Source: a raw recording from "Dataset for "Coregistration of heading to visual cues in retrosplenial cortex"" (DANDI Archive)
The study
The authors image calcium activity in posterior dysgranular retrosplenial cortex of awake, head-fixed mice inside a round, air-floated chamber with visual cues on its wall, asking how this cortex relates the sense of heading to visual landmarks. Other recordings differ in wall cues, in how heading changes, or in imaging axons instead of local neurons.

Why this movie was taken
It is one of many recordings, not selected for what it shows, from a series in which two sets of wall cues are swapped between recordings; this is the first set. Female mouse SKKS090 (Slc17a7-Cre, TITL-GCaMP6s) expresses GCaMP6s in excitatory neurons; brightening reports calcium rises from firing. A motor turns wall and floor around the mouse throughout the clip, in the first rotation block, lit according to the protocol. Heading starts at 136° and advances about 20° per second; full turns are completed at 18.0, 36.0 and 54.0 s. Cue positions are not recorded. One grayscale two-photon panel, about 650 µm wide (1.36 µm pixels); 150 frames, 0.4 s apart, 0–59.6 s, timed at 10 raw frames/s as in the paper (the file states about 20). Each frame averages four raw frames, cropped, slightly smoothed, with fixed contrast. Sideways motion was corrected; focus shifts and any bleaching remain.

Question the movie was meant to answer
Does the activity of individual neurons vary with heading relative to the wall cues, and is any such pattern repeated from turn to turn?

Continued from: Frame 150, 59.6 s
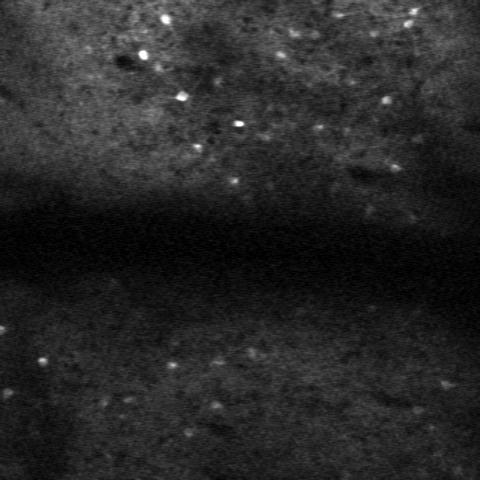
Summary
Retrosplenial excitatory neurons combine visual and heading-related input, and posterior retrosplenial cortex receives especially strong input from visual cortex [PMC13181125]. GCaMP6s reports each burst as a quick calcium rise and a decay of a second or more, smearing it over tens of degrees. Here the surroundings turned around a head-fixed mouse, so vision probably drove most of any tuning.

The active set kept changing. Somata rose and fell one after another, often in opposite directions between neighbours (5.6–7.2, 12.8 s), so a common signal loss cannot explain them. Many large bursts happened once: the soma by the small vessel near the shadow (4.0 s), and one far across the shadow (38.4–45 s) that was dark in the first two turns. A smaller set returned with the turns. A soma near the vessel shadow with a thin, probably dendritic process peaked at 12.4 and 30.0 s and was nearly lost by 33.6 s. A small soma across the shadow peaked near 12.4, 30.0 and 48.8 s. Only the compact soma beside the brightest cell's vessel stayed steadily bright throughout. Brief axial movements altered many cells at once (3.2–4.0, 21.6, 54.8–56.8 s), so some apparent onsets were refocusing.

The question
Partly yes. Individual neurons brighten at different phases of rotation, and a few repeat from turn to turn. Among the 90 brightest somata, about 14 resembled themselves across the three turns better than 95% of time-shifted versions, against four or five expected by chance; most showed no repeat. In freely moving mice only about 12% of retrosplenial units met a head-direction criterion [PMC10932540], so sparse tuning would not be surprising.

The repeats cluster. Ten of those somata, on both sides of the shadow, rose near 16° (12.0, 30.0, 48.0 s) in all three turns, more than time-shifted data gave at any phase in 99% of trials. The thin-process soma has the most consistent timing, but its third peak is only about a fifth of its first. The small soma across the shadow is clear in turns one and three and weak in turn two, and it was also bright at the start of the clip.

The sudden depth excursions show no 18 s rhythm, and the repeated onsets near 16° are mostly rises with few matching falls, which favours firing. Neuropil brightens slightly and its fine texture changes weakly at the same phase, so a small turn-locked movement is not excluded. The frames at 5.6 and 59.6 s share a heading of 248°, yet many bright somata differ, and the late riser at 59.6 s is not a repeat. Heading and landmark tuning cannot be separated here.

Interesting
1. The thin-process soma, a distant soma with a short process and the small soma across the shadow rise together near 8–24° on successive turns. They may share a landmark input. Confidence is moderate for the recurrence and low for the cause: arousal or running triggered by a cue could do the same, and two other turning recordings, one from this mouse, gave no equally clear common phase. Many depth-corrected turns, with cues moved or removed, would test this.

2. Most large bursts occur in one turn only, and different neurons are active at 248° in turns one and four. Responses may depend on arousal, running or gaze as well as heading, or change with repeated exposure. In a recording from another mouse, somata kept fluctuating about as strongly for some 15 s after rotation stopped, so such turnover need not come from heading. Confidence is moderate, limited by depth changes. Recording pupil and locomotion with volumetric imaging would separate these.

3. The compact soma beside the small vessel stays very bright throughout. It may fire tonically or have high resting fluorescence, perhaps with indicator in its nucleus. Its persistence is secure, its cause is not. Unsaturated z-stacks, a calcium-independent marker and targeted electrical recording would distinguish these.

